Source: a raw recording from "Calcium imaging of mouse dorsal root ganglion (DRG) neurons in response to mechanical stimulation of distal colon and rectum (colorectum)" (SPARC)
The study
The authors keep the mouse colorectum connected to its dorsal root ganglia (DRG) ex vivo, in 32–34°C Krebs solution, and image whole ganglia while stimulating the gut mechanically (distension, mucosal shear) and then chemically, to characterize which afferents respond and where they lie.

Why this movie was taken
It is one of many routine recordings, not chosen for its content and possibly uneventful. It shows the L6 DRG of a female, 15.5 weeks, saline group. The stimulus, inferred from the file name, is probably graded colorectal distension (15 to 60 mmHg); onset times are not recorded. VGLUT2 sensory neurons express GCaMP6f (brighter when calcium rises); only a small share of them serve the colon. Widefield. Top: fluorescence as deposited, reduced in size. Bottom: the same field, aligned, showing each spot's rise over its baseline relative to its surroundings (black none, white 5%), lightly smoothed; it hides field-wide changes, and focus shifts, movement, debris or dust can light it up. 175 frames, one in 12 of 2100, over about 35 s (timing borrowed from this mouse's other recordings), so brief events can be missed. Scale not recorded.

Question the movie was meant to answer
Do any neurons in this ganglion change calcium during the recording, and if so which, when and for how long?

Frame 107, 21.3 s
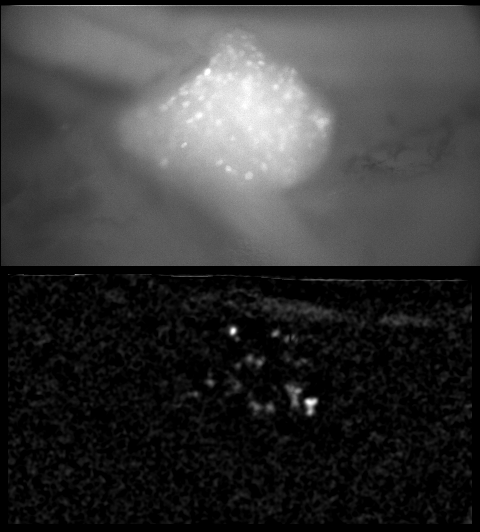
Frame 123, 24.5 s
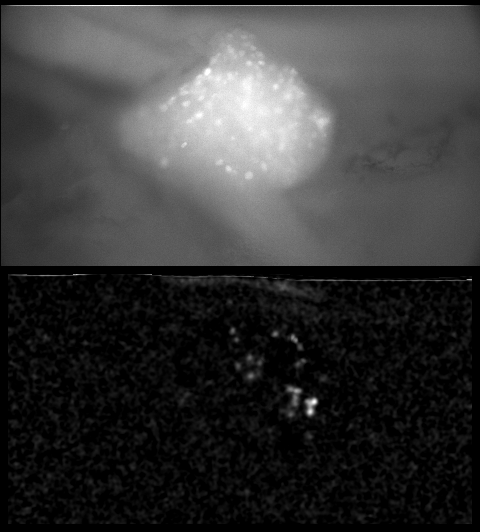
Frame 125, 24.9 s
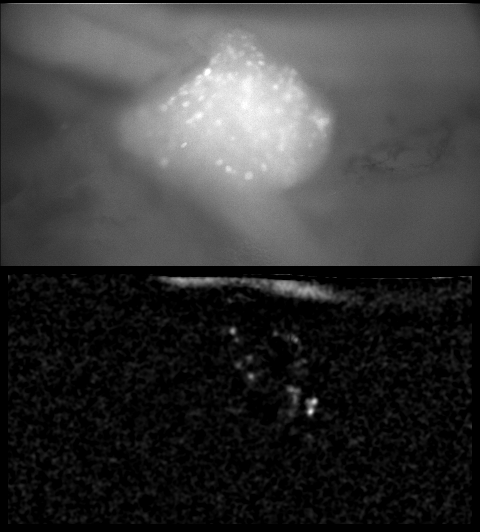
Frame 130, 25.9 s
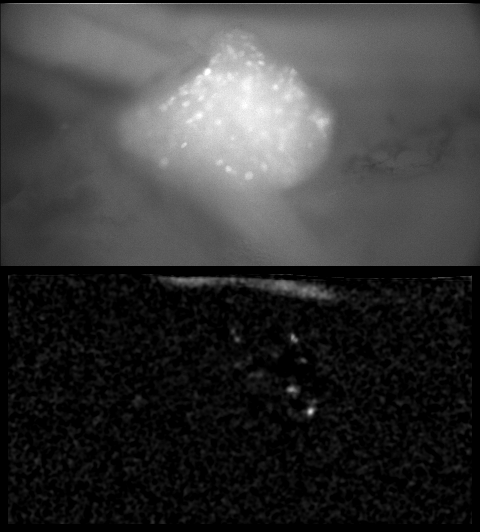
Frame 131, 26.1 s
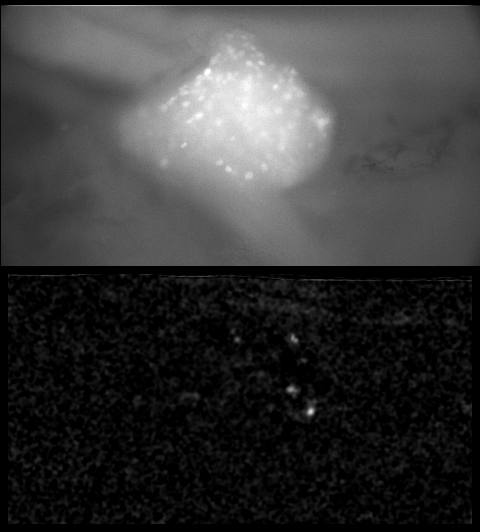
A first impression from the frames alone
Two adjacent afferents respond in a graded, sustained way to the third and fourth probable stretches. Frames: both somata are near rest at 19.5 s, climb for about a second after the third pull has finished, hold for about 5 s, fade within about a second of release (inner one first), refill from 26.4 s and are brighter in the fourth hold. In the second hold, at similar displacement, they gave only a brief, weaker rise. Knowledge: slowly adapting, high-threshold colorectal afferents encode pressure this way. Inference: the response follows pressure rather than position, because it grows while displacement does not. Earlier notes report the site also responding at other focal planes and not to shear. Neither the pressure steps nor the depth of the tissue was measured.

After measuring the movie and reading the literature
Two neighbouring cells brighten with stronger gut stretch
Two neighbouring nerve cells in one mouse ganglion brighten during the later, probably stronger, gut stretches in all three stretch recordings and in none of three fluid-flow recordings, as expected of an already described class of gut stretch sensor.

The tests that would prove pressure coding, a pressure log, shuffled steps and a calcium-insensitive reference, cannot be run here. The reader's observation holds; its explanation holds in part.

Two spots about 8.5 display pixels apart light up in raw fluorescence during the third and fourth pulls and fall after each release. Both reach half their rise about 0.6 s after the third pull and lose half about 0.8 s after the fourth release. Fitted shift, blur and gain predict 1.0 to 1.4% where 5.4 to 7.5% is observed, and a third cell 10 pixels below stays bright through those releases. Smoothing or projection is not the source, since the traces come from the unsmoothed panel; alignment, reduction and frame skipping do limit amplitudes and timing.

Repetition is the best evidence. The pair responds in 3 of 3 distension runs of this ganglion and in 0 of 3 shear runs, where the same measure finds other responding spots of up to 8.3%. Outer's level rises at every step in 3 of 3 runs. Inner rises from hold 2 to hold 4 in 3 of 3, but its hold-3 response in lyr3_2 is small.

Some measurements go the other way. Outer's fourth rise in the main movie is smaller than its third when measured from the preceding rest, and in lyr1_2 its second and third are equal. Displacement is flat over holds 2 to 4 in two runs but larger in hold 4 of lyr3_2. Inner's hold-2 response in the main movie changes with the measure, from 0.12 to about 2% above prediction, and is near zero in the other planes. Outer's hold-2 response is sustained rather than brief in those planes. So 'pressure rather than position' is favoured, not shown, and step order remains possible.

'Slowly adapting' is not shown: the indicator decays over about a second and inner sags in one hold.

If the holds are 15, 30, 45 and 60 mmHg, as the lab's protocol states, outer meets its definition of a high-threshold muscular afferent: no response at 15 or to shear, response from 30. Inner fits less exactly. The class is described in PMC6513768, where it makes up 17 to 21% of afferents and clusters in caudal L6, so two neighbours are unremarkable.

This is a reproducible example of a described class, in two cells of one animal. What is left as new is a possible threshold difference between neighbours, clear in 2 of 3 runs.

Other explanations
Rivals 1 to 3 share the remaining 18% or so; rival 4 is separate, since it accepts the cells and disputes only the grading.

1. Movement, focus or alignment artefact, about 5%. For: every response coincides with a pull; depth unmeasured; some of the hold-2 signal fits it. Against: predictions far below holds 3 and 4 in main, and outer exceeds prediction in holds 2 to 4 of 3 of 3 runs; the third cell does not switch off at release.

2. One cell plus scattered light, about 5%. For: the best unmixing width in main is broad (3.5 px, the largest tried) and the spots overlap. Against: two peaks; opposite hold-3 slopes in main; in lyr3_2 hold 2 outer unmixes to 4.8 and inner to 0.7.

3. Neurons or axons excited by traction on the nerve rather than by the gut wall, about 8%. For: stretch and pull coincide, displacement grows at hold 4 of lyr3_2, and an equivalent pull was not applied in shear. Against: equal displacement with unequal response in 2 of 3 runs; shear runs also shift by 1.3 to 3 px without a response, though their timing differs.

4. Step order (sensitisation or calcium build-up over short rests) rather than pressure as the main cause of grading, about 20%. For: always ascending; outer has not recovered at the last rest in main; flat step 2 to 3 from rest in lyr1_2. Against: in lyr3_2 and lyr1_2 the fourth rise from rest is the largest in both cells.

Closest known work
Nearest, opened: PMC6513768. Same: L6 DRG GCaMP6f, the same 5-s graded steps and shear; high-threshold muscular class 17 to 21% of afferents by sex, clustered caudally in L6; Figure 3B caption describes graded-distension recordings; signal size called a qualitative guide to firing rate. Differs: the parts read give no account of two neighbours with different thresholds, nor of repeats across planes. That is all that is left as new.

PMC7991386 (opened): same definitions, thoracolumbar and lumbosacral, males.

PMC10564127, PMC9916822, PMC9330736 (not opened, search openings only): satellite glia and coupling in ganglia; relevant only if adjacency meant coupling, not tested here.

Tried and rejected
Phase correlation of the raw panel as a pull measure: jittery, panel probably already aligned, so the black strip was used. First trace script failed on a formatting error, rerun. Shift, blur and gain fits did not reproduce holds 3 and 4. Unmixing the three spots in the main movie was inconclusive, the best width being at the edge of the range tried. The first version called inner silent in hold 2 in all runs; that was too strong for the main movie. Further searches gave no closer match.

